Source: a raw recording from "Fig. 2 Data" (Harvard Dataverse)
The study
The project measures the maturation time of fluorescent proteins in living cells. In this experiment, live bacteria (E. coli, inferred) of three strains share one agarose microfluidic chip: mut1 and mut2 (inferred GFPmut1 and GFPmut2) and MG (inferred non-fluorescent parent, an autofluorescence control).

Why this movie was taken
It is one of 20 track crops from one time-lapse experiment, here mut2, track 1 of field 2; it was not singled out for an event. The track is 100 µm long and 1.2 µm deep, with flow gutters at its ends (layout inferred). Medium is M9-based; logged temperature 34.5 (°C inferred). Top panel: phase contrast, cells dark. Bottom: GFP-channel fluorescence of the same place and time, brighter meaning more signal, including autofluorescence. 125 frames, one every 3 min (unit inferred), 0 to 372 min; 0.099 µm per pixel in the full-size movie. No stimulus or medium switch is recorded. Fluorescence is lightly smoothed and background-subtracted, with fixed contrast and no bleaching correction. Promoter is not recorded. Loose cells outside the track may be another strain.

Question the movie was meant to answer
How do the cells in the track and their GFP-channel signal behave over time, and does the signal differ between cells?

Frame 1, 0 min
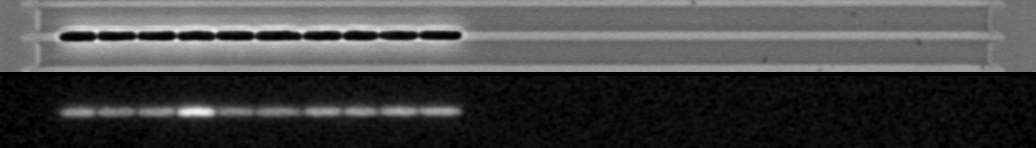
Ten rod-shaped bacteria, probably *E. coli* carrying GFPmut2, lie end to end in a groove so narrow that they can grow and divide only along one line. Medium from the end gutters, and probably diffusion through the agarose, feeds them. Normally each rod elongates, builds a septum at mid-cell and splits into two sisters, so neighbours in such a file are often close kin.

GFP fluoresces only after the translated protein folds and its chromophore cyclises and is oxidised by molecular oxygen. A cell's signal therefore reports mature GFP plus autofluorescence, set by synthesis and maturation against dilution as the cell grows. With no switch recorded, the movie should follow that balance through growth and inheritance rather than a response to a stimulus.

The cells are now about 4 µm long and fill roughly 40% of the track, toward one end, leaving room to expand. All ten fluoresce along their bodies, as expected for a soluble cytoplasmic protein. The fourth cell from the nearer gutter is clearly brighter than the others, which differ only modestly. It may hold more mature GFP through expression noise, gene dosage or inheritance, or it may be physiologically abnormal; its growth and its descendants' brightness should help distinguish these. One frame cannot show growth.

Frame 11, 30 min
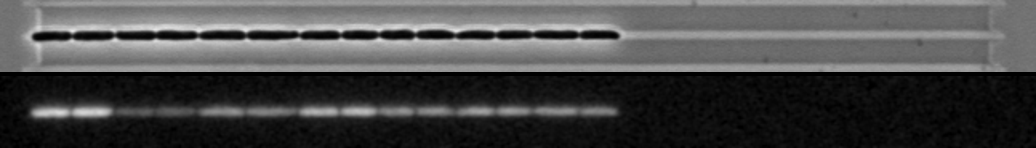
All seven families still in the track have grown and divided once. The original fourth to tenth cells now make up 14 rods, and together they are about twice as long as at the start. This gives a mass doubling time near 30 min, so the cells are well fed. Divisions were loosely synchronous, and the dim neighbour of the bright cell was among the last to split.

Growth pushes the file both ways, and the three founders nearest the close gutter, with their daughters, were lost there by 30 min. One hung bent out of the track at 15 min. Gutter flow probably carried them off.

The bright founder elongated and divided normally, which argues against a sick, non-growing cell. Both daughters remain bright, as expected when septation splits cytoplasmic GFP evenly. The neighbouring family grew about as much yet dimmed, so their difference more likely reflects GFP synthesis than dilution. Without new mature GFP, one doubling would halve its concentration; the bright pair seems to have lost less, suggesting continued production.

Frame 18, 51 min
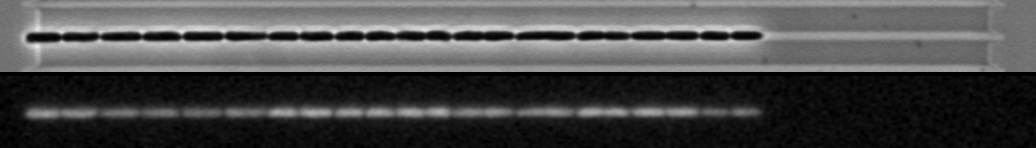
Expression differences in this file are proving temporary. The dim family next to the lost bright one gained GFP signal while growing: its surviving inner member lengthened about 1.7-fold and divided by 51 min, and its daughters now outshine the four granddaughters of the next founder, which have dimmed. Brightening during growth means mature GFP accumulated faster than dilution removed it. Because the adjacent family faded, a general change in illumination or focus is unlikely. Fluctuating transcription or gene dosage could explain this.

Near the open end, two sister cells and their daughters have also drifted apart in brightness, so kinship only partly predicts signal.

Both bright sisters left through the near gutter, one by 33 min and the other by 42 min, followed by one dim-family cell at 45–48 min. Their loss narrowed the brightness range and ended that inheritance test. The eleven remaining rods became 21, with one still undivided, and lengthened 1.6-fold, so doubling stays near 30 min.

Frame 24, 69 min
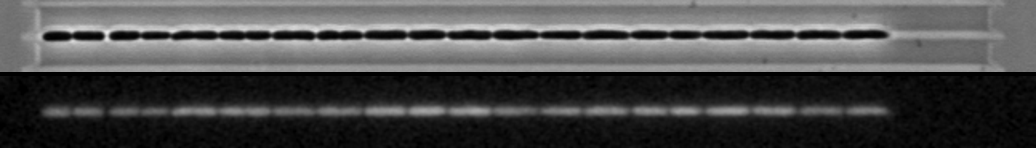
The file keeps growing exponentially while the near gutter removes cells by position rather than brightness. Both daughters of the dim family that had brightened were gone by 54 min, ending that lineage, and two dim cells followed, each seen protruding into the gutter one frame before it vanished. The 17 rods that remained lengthened about 1.5-fold in 18 min, a doubling time of about 33 min, and the file now fills nearly 90% of the track.

Division is coming in a staggered third wave. The late divider split early in the interval, the two surviving dim rods divided around 63–66 min, and two or three rods further in are now dividing or just divided. Most others have lengthened without splitting.

Sister cells again diverge. A probable pair at mid-file matched at 51 min, but one is now clearly brighter. The outermost cell also outshone its neighbour, by about a quarter at 57–63 min, but the two are nearly level again at 69, so that difference lasted less than a generation. Both members of each pair grew similarly, so unequal GFP production, probably from expression noise, explains this better than unequal dilution.

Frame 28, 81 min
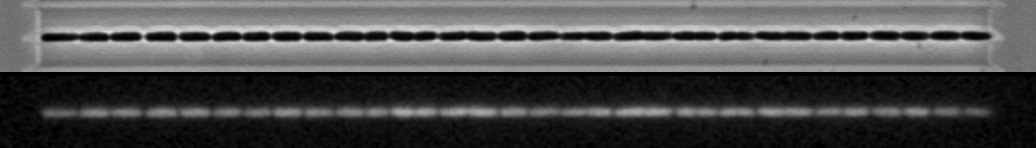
The population has reached its space limit without obvious slowing: the file now spans the whole track, its outermost cell at the far gutter. Three of the four rods from the near-end dim family left one at a time through the near gutter. The 19 rods that stayed lengthened about 1.27-fold in 12 min, a doubling time near 35 min, so their packing is not yet clearly costing them growth. Ten divided, giving about 29 rods, and a few at mid-file are constricting. Further growth should now expel cells at both ends.

GFP differences have some memory, but not a fixed ranking. The mid-file pair that had diverged both grew about 1.3-fold and divided; the brighter one's daughters both remain brighter, consistent with inherited GFP plus unequal production. Conversely, the far outermost cell's daughters now look dimmer than at least the adjacent daughter of the neighbour it had outshone. Fluctuating expression could explain that reversal, although uneven illumination near the end may contribute.

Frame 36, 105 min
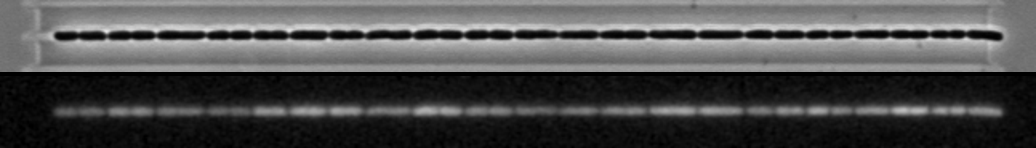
The track now works as a continuous culture: the cells keep growing, and expulsion at both ends holds their number near constant. Packing coincides with uneven growth, though. Between 84 and 105 min the near and middle rods lengthened about 1.5-fold, doubling in roughly 36 min, but the outermost 25–30 µm toward the far gutter lengthened only about 1.26-fold, a doubling time near 60 min. Poorer supply or resistance to pushing there are possible. About six rods left through the near gutter and four through the far one. Many survivors first lengthened; several have now divided or are constricting.

One far loss was a resident that had raised its GFP. It brightened step by step, about 1.7-fold from 81 to 93 min, as the rod outside it left and it became the outermost cell; it was bent into the gutter at 93 and gone by 96. It lengthened by less than a fifth meanwhile, so mature GFP was made much faster than growth diluted it. The next cell at that mouth stayed dim, which argues against an optical effect of the position.

Another resident, the third rod from the far end, brightened from 96 to 105 min while lengthening. The bright mid-file pair stayed brighter than many others after growing about 1.5-fold, showing sustained production.

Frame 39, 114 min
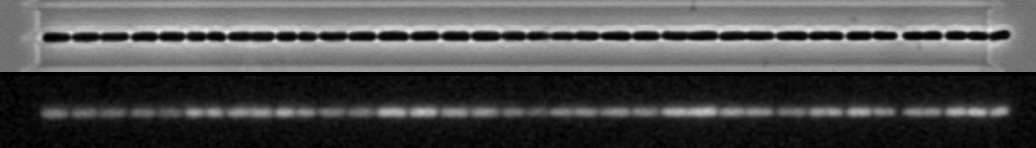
The track is still running as a steady culture. Near and middle rods lengthened about 1.19-fold in 9 min, a doubling time near 36 min, but those toward the far gutter only about 1.1-fold, so the far-side lag continues. Three rods left through the near gutter and two through the far one. Several interior rods divided, replacing those losses.

Cells are apparently not always pressed tightly together. A gap opened behind the near four rods at 111 min and closed by 114, and another now sits behind the five outermost far rods. Pushing by neighbours alone should not separate a file, so gutter flow probably drags the end segments outward at times. Any growth pressure can therefore be released intermittently.

Expression differences persist at matched growth. The bright mid-file pair lengthened about 1.24-fold and gained a little signal, whereas two moderately bright families nearer the close gutter grew almost as much and merely held level or slipped slightly. Different GFP production explains this better than dilution. The far rod that had brightened has divided, and both daughters are similarly bright, consistent with inheritance, but they now lie just behind the cell at the exit.

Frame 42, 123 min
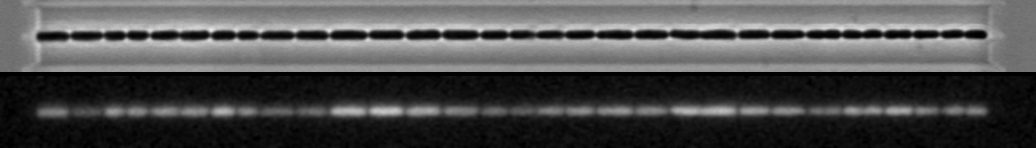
The track again loses cells faster than division replaces them: six rods leave while only about three mothers separate, all by 117 min, leaving about 31; the others simply lengthen. Three exit singly through the near gutter. At the far mouth, three vanish together between 117 and 120 min, including one still inside the track, which supports outward drag by flow. They include both bright daughters of the far rod that had brightened, ending that inheritance test. The gap behind the far group had closed by 117 min, and growth brings the file back to the mouth by 123.

The near and middle rods lengthened about 1.19-fold, a doubling time near 36 min, and the outermost far rods about 1.14-fold. Cells about two-thirds of the way along barely moved while those nearer the close gutter travelled several micrometres toward it, so position determines how long a lineage survives here.

Two bright pairs grew about 1.19-fold each and stayed bright. The rod on the inner side of the nearer pair brightened while lengthening similarly, probably through increased GFP production.

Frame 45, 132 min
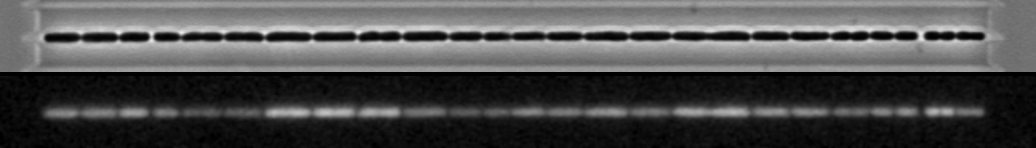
Expulsion still outpaces division, leaving about 27 rods from 31 as the survivors lengthen. Four cells exit through the near gutter, two of them between 126 and 129 min, including one that had been fully inside the track. Two leave singly at the far mouth. Brief gaps behind the end groups again suggest outward drag by flow. Near the far end, one rod has split, and the bright cell there has nearly finished or just finished septation.

Near and middle rods lengthened about 1.2-fold, a doubling time near 35 min, while the outermost far rods managed only about 1.12-fold, so the far-side lag persists.

The clearest expression contrast is between immediate neighbours. Three bright rods and the two dim rods beside them all grew about 1.2-fold, yet the trio stayed bright and its innermost member now nearly matches the other two. Equal dilution leaves unequal GFP production as the likelier cause. Growth carried the trio 4–6 µm toward the near exit, while the other bright pair lies beside the almost stationary region and is better placed to persist.

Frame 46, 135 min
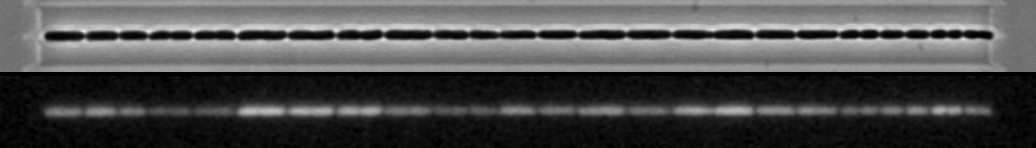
Loss and division balance over these three minutes: the outermost rod leaves through the near gutter, nothing leaves at the far mouth, and one rod divides, so about 27 cells remain. An interior stretch lengthened about 1.06-fold, consistent with the earlier doubling time near 36 min.

The outer of the two dim rods beside the bright trio is the one that split, and both daughters are still dim. This fits septation simply partitioning cytoplasmic GFP, which halves each cell's amount but leaves its concentration unchanged. The trio stays bright while moving about 2 µm toward the near exit, and its innermost rod is constricting at mid-cell.

The gap behind the far group has nearly closed because the rods behind it advanced faster than the group itself, as expected when growth refills a space. The bright far cell's two halves now look separate and similarly bright. The other bright pair still borders the almost stationary region; a slight brightness difference between its members is too brief to interpret.

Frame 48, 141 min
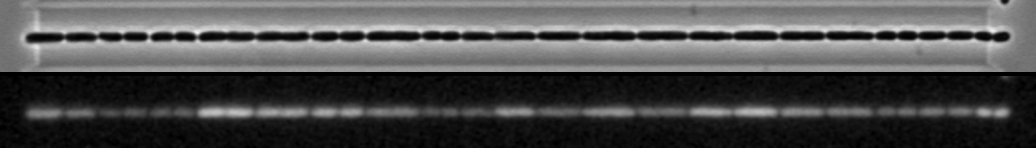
The culture stays balanced: about 27 or 28 rods remain because two losses are matched by at least two divisions. Between 135 and 138 min one rod leaves at each end. The near one had been fully inside the track, and a gap opens four rods in, again suggesting outward drag; growth closes it by 141. An interior stretch lengthens about 1.12-fold, keeping the doubling time near 36 min.

Septation finishes in both a dim and a bright rod, the inner dim neighbour and the innermost of the trio. The dim sisters match each other and the trio's new sisters stay bright, as equal partitioning predicts. The two groups grew almost equally (about 1.1-fold), so their contrast still points to unequal GFP production.

The stationary region now lies near mid-track. The other bright pair has moved about 2 µm toward the far exit, so its position is less sheltered than I suggested. The bright far sisters now occupy the far mouth, one protruding into the gutter.

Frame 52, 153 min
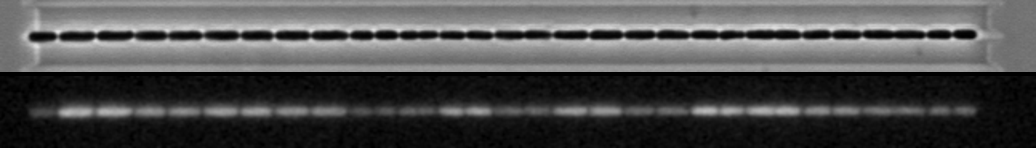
Division and expulsion balance again: nine rods leave and about nine complete separation, keeping about 28. Five exit through the near gutter and four through the far one. Two near rods vanish together between 147 and 150 min, one of them fully inside the track, and a gap opens between two bright sisters before closing by 153, again fitting flow drag on a growing file. An interior stretch lengthens about 1.28-fold, a doubling time near 34 min.

At mid-file, alternating bright and dim mothers divide into similarly bright or dim sisters. Adjacent families grew alike (about 1.3-fold), so this mosaic reflects inherited GFP sustained by unequal production. The near trio is now six rods; its middle family looks dimmer than the outermost despite similar growth.

The far exit removed both bright sisters by 144 min, and one dim-family rod remains at the near mouth. The other bright pair, now constricting, is again beside the stationary region, so my doubt about its shelter was premature.

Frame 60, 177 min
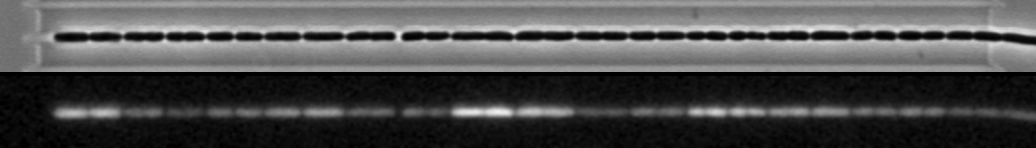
One mid-file cell now makes GFP faster than its probable sister. The two matched at 153 min and each lengthened about 1.75-fold, yet the one nearer the close gutter brightened from about 156 min to become the brightest tracked resident, about 1.7-fold up by 174. Its sister rose only modestly and later, so unequal dilution cannot explain the split. A transcriptional burst or gene-copy difference probably raised synthesis. The related GFPmut3 matures in about 5 min in *E. coli* [PMC3796512]; if GFPmut2 is similarly quick, such a rise would show promptly. The bright cell is now constricting, with signal in both halves.

A longer interior stretch grew about 1.6-fold, keeping the doubling time near 35 min. The bright families still beside the stationary region grew only about 1.5-fold, so slower dilution may help sustain their signal.

The near gutter removed eight of the rods present at 153 min, the last after it began dividing, while the far one took two. Many survivors divided, maintaining the file. Brief gaps again suggest drag, yet a rod protruding well beyond the far mouth has resisted removal since 174 min.

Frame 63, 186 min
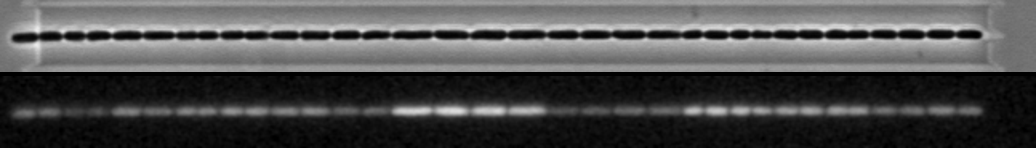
The brightest tracked resident has divided, and its family and its probable sister's are converging in GFP. Its own signal passed its peak near 174 min and has slipped by about a tenth by 186, while the sister's line gained about as much. At 177 min the two differed clearly; now their four rods look much more alike. Both families grew about 1.25-fold, slightly faster than the interior stretch (about 1.2-fold, a doubling time near 34 min), so GFP production must have outpaced dilution in the sister's line. The earlier split may therefore have been partly a matter of timing, with a weaker rise in synthesis starting later.

The bright rods beside the stationary region lengthened only about 1.1-fold, which strengthens the case that slower dilution helps sustain their signal, although measurement over nine minutes is rough.

Both gutters removed two rods. At the near end, a bright pair slid outward together by 180 min, leaving a gap behind, and was gone by 183, its inner member having still been inside the track. The far rod that had resisted removal bent sharply at 180, then vanished with its neighbour. Growth quickly refilled the near end.

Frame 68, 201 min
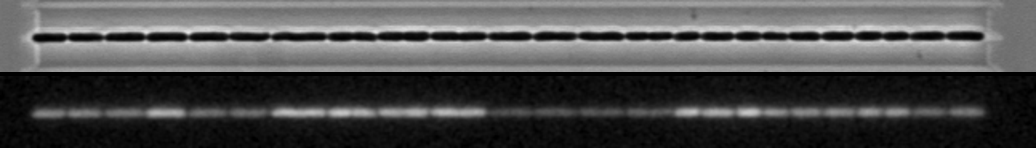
The culture swings toward elongation without replacement: ten rods leave (eight near, two far) and I see no clear new separation, so about 34 rods become 24 longer ones, several apparently starting to constrict. Many divided recently, so residual synchrony probably explains this lull. The interior lengthened about 1.33-fold, a doubling time near 36 min. Grouped near losses included rods fully inside the track, again fitting flow drag.

The burst in the mid-file bright quartet is subsiding. Its rods lengthened about 1.4-fold and dimmed modestly, apparently less than dilution alone predicts, so GFP production probably fell without stopping. The adjacent dim quartet grew equally and stayed dim.

Closer to the near gutter, one rod brightened from about 195 min while its probable sister did not, though both lengthened about 1.4-fold: another divergence in GFP production. The bright rods by the stationary region grew only about 1.27-fold, supporting slower dilution there, but one also outshines its neighbour, so production probably varies too.

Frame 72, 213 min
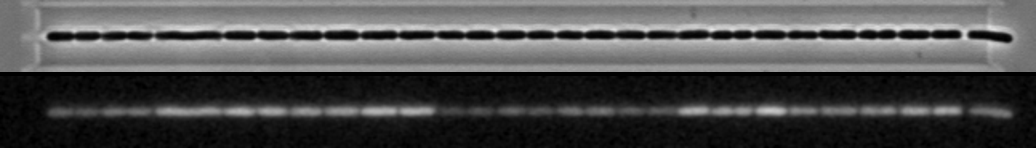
The lull has ended in a burst of division, supporting residual synchrony. Nine long rods between the near end and the stationary region separate, while the shorter rods farther along mostly just lengthen. Five cells leave, so 24 become about 28. Near and middle rods lengthen about 1.3-fold, doubling in roughly 32 min, but rods beyond the stationary region only about 1.19-fold, nearer 48 min.

Near losses come one per frame and include the rod that had brightened from about 195 min. It was constricting at the mouth at 210 and gone by 213, ending that test. One rod left at the far end, and its successor is now bent into the gutter.

The bright trio beside the stationary region grew about 1.24-fold against about 1.3 in its dim neighbours. Since 153 min the bright families there have doubled in about 44 min and the adjacent dim ones in about 32, so slower dilution does help sustain their signal. It could raise GFP only by about a third, however, and the contrast is more than two-fold, so production must differ as well. The dim quartet is now eight dim rods. Most of the bright quartet has divided into similarly bright sisters, only slightly dimmer after about 1.3-fold growth, so production evidently continues.

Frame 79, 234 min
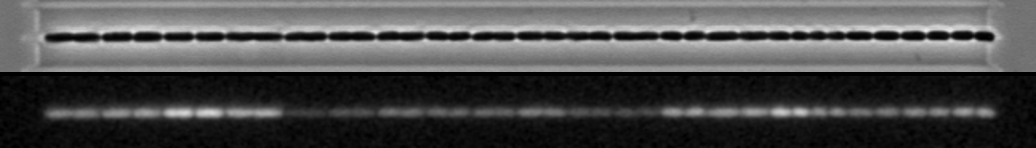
Growth is strongly uneven along the file, so a single doubling time near 36 min cannot describe it. The innermost near bright rods and the eight dim rods lengthened about 1.6-fold, doubling in roughly 32 min, whereas the outer far stretch managed only about 1.3-fold, nearer 59 min, and its rods are much shorter. *E. coli* is generally smaller when growing slowly, so the far side may be less well fed, although short rods are harder to measure.

Slower dilution therefore helps sustain signal there, but it is not the whole cause: the brightest far rod divides into bright sisters beside a dim family that grew equally slowly. The near bright rods and dim octet also keep their contrast at matched growth, so GFP production differs. The two innermost bright families have diverged, with one rod's daughters now brighter.

At least seven rods leave near and two far. At 219 min an outgoing near pair leaves a gap, again suggesting drag, while divisions raise the count to about 30.

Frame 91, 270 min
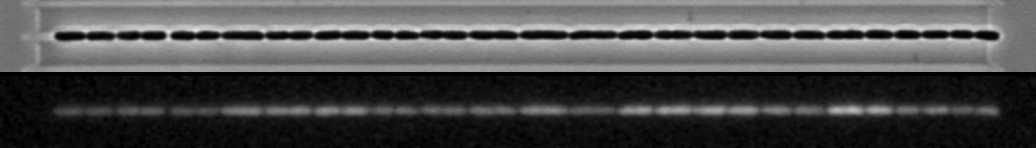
The far side has partly recovered its growth: its bright stretch lengthened only about 1.17-fold from 234 to 246 min, then about 1.6-fold by 270, a doubling time near 35 min against roughly 32 min for the rods nearer the close gutter. The rods closest to the far exit still lagged, at about 1.45-fold, or 44 min. The lag is therefore variable rather than fixed, but it has not gone. The brightest far pair lengthened about 1.6-fold after 234 and faded by about a fifth, much less than dilution alone would cause, so production continued.

Two sisters from a dim mother, newly separate at 240 min, have diverged beside that stretch. Each lengthened about 1.65-fold since 246, but the sister nearer the close gutter is now clearly brighter, showing unequal GFP production after similar inheritance.

The near gutter took about 15 rods, erasing all eight bright ones by 258 min; three vanished between 246 and 252, two of them previously inside the track, again suggesting drag. Five left at the far end. Numbers fell to about 27, then a burst of division by 270 restored about 30, fitting residual synchrony.

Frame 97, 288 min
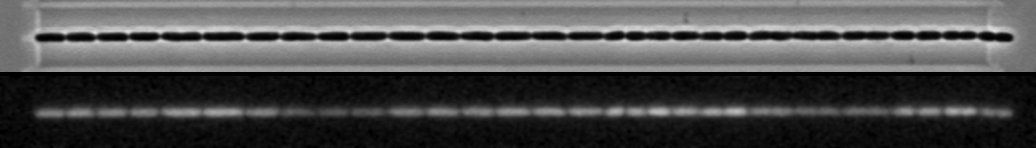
Division again replaces the cells lost: six rods leave near and three far, while about as many mothers separate, several of them around 276 min, so the file stays near 29 rods. Two near rods go together between 282 and 285 min, one previously well inside the track, and gaps open behind the new end rods before closing by 288, again fitting flow drag.

The dim sister family from the 240 min pair is catching up. It lengthened about 1.5-fold and divided, matching its brighter relatives, yet gained signal, mostly after 276 min, so GFP production must have outpaced dilution. The sisters' split again looks partly like differently timed synthesis.

The nearer interior grew about 1.46-fold, doubling in roughly 33 min. Toward the far end, bright rods lengthened only about 1.3-fold and the dim ones between them nearly 1.5-fold, so dilution may sharpen that contrast. Yet one bright far line still faded while a bright pair nearer the close gutter grew about 1.5-fold and brightened slightly, so changing production matters more.

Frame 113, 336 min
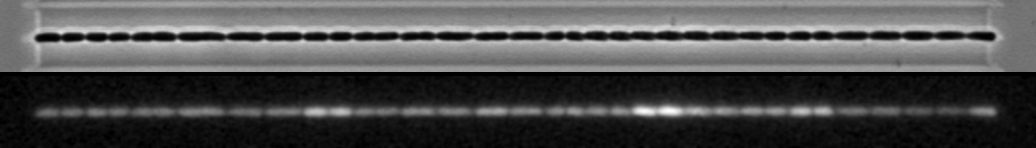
One cell beside the stationary region has raised its GFP output, climbing about 1.6-fold from about 309 to 330 min. It lengthens about 2.1-fold and divides by about 321 min into the file's two brightest sisters, while its neighbour toward the far exit grows and divides similarly but stays moderate. Unequal synthesis, perhaps a transcriptional burst, explains this better than slower dilution.

A second rise starts nearer the close gutter: one of two probable sisters, separate by about 303 min, brightens from about 312 and divides. From 312 to 336 its family goes up about 1.7-fold while lengthening nearly 1.6-fold; its sister's lengthens about 1.5-fold without brightening. The difference again points to GFP production.

Growth differs by position. Rods around the stationary region double in roughly 46 min, but that nearer sister family in about 35 min, and a family toward the far exit in about 30. Slow growth now sits mid-file rather than at the far end. Central nutrient depletion or crowding is possible.

The ten rods nearest the close gutter at 288 min, bright and dim alike, are gone with their descendants. Divisions keep numbers above 30, and a gap inside the far mouth at 327 min refills by 336.

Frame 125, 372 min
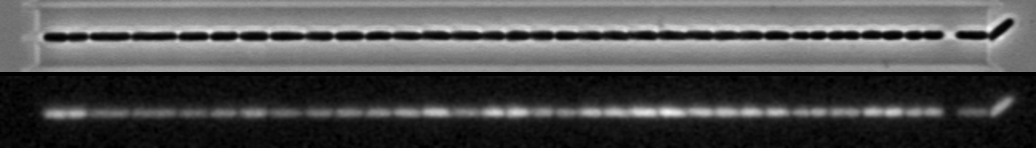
Both earlier GFP rises subside, but new ones start, so the contrast narrows without expression settling. The brightest sisters beside the stationary region double and divide. The one toward the far exit outshines the other, and by 372 min its daughters only modestly exceed their far-side neighbours. The nearer bright pair peaks by about 348 min, then fades by under a fifth as it lengthens about 1.4-fold by 366. Both fall less than dilution alone predicts, so synthesis slowed without stopping.

At mid-file, a rod a little toward the close gutter from the brightest sisters gains about 1.6-fold by 351 min; its probable sister rises with it to about 345, then falls back. The first also grew more slowly, so dilution may contribute. The next family inward gains similarly while lengthening about 1.9-fold and dividing, which requires faster GFP production.

The bright stationary families doubled in about 33 min and the nearer pair in about 39, against roughly 43 for the rods between them, so slow growth did not make them bright.

Growth and drag clear every rod ahead of the nearer pair by 366 min, then one bright sister; the survivor is dividing. Two far rods now slide outward, leaving a gap. Division holds the file above 30 cells: expression fluctuates, but position decides which lineages persist.

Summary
Each *E. coli* rod elongates, divides at mid-cell and passes GFP to both sisters; its signal balances the synthesis and maturation of new GFP against dilution by growth. Ten rods filled about 40% of the track at 0 min and divided with a doubling time near 30 min. They filled the track by 81 min. Thereafter growth, and probably gutter flow, expelled cells at both ends, while division held about 24–34 rods. Near and middle rods mostly doubled in 31–37 min until about 290 min, but rods toward the far gutter were often slower, 45–60 min or more at 84–141 and 201–246 min; by 312–336 min the slow zone was mid-file. Division came partly in waves, with lulls around 84–99, 117–126, 153–162 and 186–198 min, and became steadier after about 290 min.

GFP differences were inherited, then drifted. The bright founder's daughters were expelled by 42 min, and a resident that brightened about 1.7-fold from 81 min was lost by 96. A bright-dim mosaic developed by 141 min, and dim and bright families stood side by side at 213 min. Further rises began around 156 and 309–312 min; the later two had subsided by 372 min, while others had begun at mid-file.

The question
The movie answers the descriptive question clearly: the cells grow, divide and are replaced throughout, and their signal differs between cells at every stage (0, 141, 213 and 372 min). Sisters usually start alike, but some diverge within a generation (153–177, 240–270 and 312–336 min). Neighbours often kept their contrast at similar growth, so unequal GFP production is the main likely cause; slower dilution helped the bright families beside the stationary region (44 against 32 min doubling at 153–201 min) but cannot account for their more than two-fold contrast.

The cause is only partly answered. Promoter activity, gene dosage and maturation are not separated; in other *E. coli* work, cell-cycle effects including gene replication caused about half of expression-rate noise [PMC4750204]. A no-GFP MG track from the same chip reads about one-seventh of the typical signal here and a third of the dimmest rods', so autofluorescence is small and dim rods still hold GFP. Uncorrected bleaching limits long-term brightness comparisons. No maturation time can be read from this movie, because synthesis was never stopped.

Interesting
1. Some sisters split in brightness, then the dimmer family caught up (177–186 and 270–288 min). This could mean differently timed synthesis bursts rather than fixed expression states. I am fairly sure of the divergence, less of the cause. Automated lineage tracking, with a second reporter on the same promoter or a gene-copy marker, would test it.

2. Gaps opened and rods still inside the track vanished in groups (117–120, 180–183 and 246–252 min), so flow drag probably adds to growth pressure. Position, not brightness, appeared to decide survival. I am moderately confident; varying gutter flow would test it.

3. Growth varied along the file: the far side lagged from the time the track filled, partly recovered by 153 and again by 270 min, and rods near the stationary region later slowed. A second GFPmut2 track also had slow patches in its far half. I am fairly confident of the pattern, not of its cause; local nutrient or oxygen shortage or crowding is possible. Comparing many tracks, shorter tracks and different oxygen supplies would help; oxygen matters because it also limits GFP maturation.

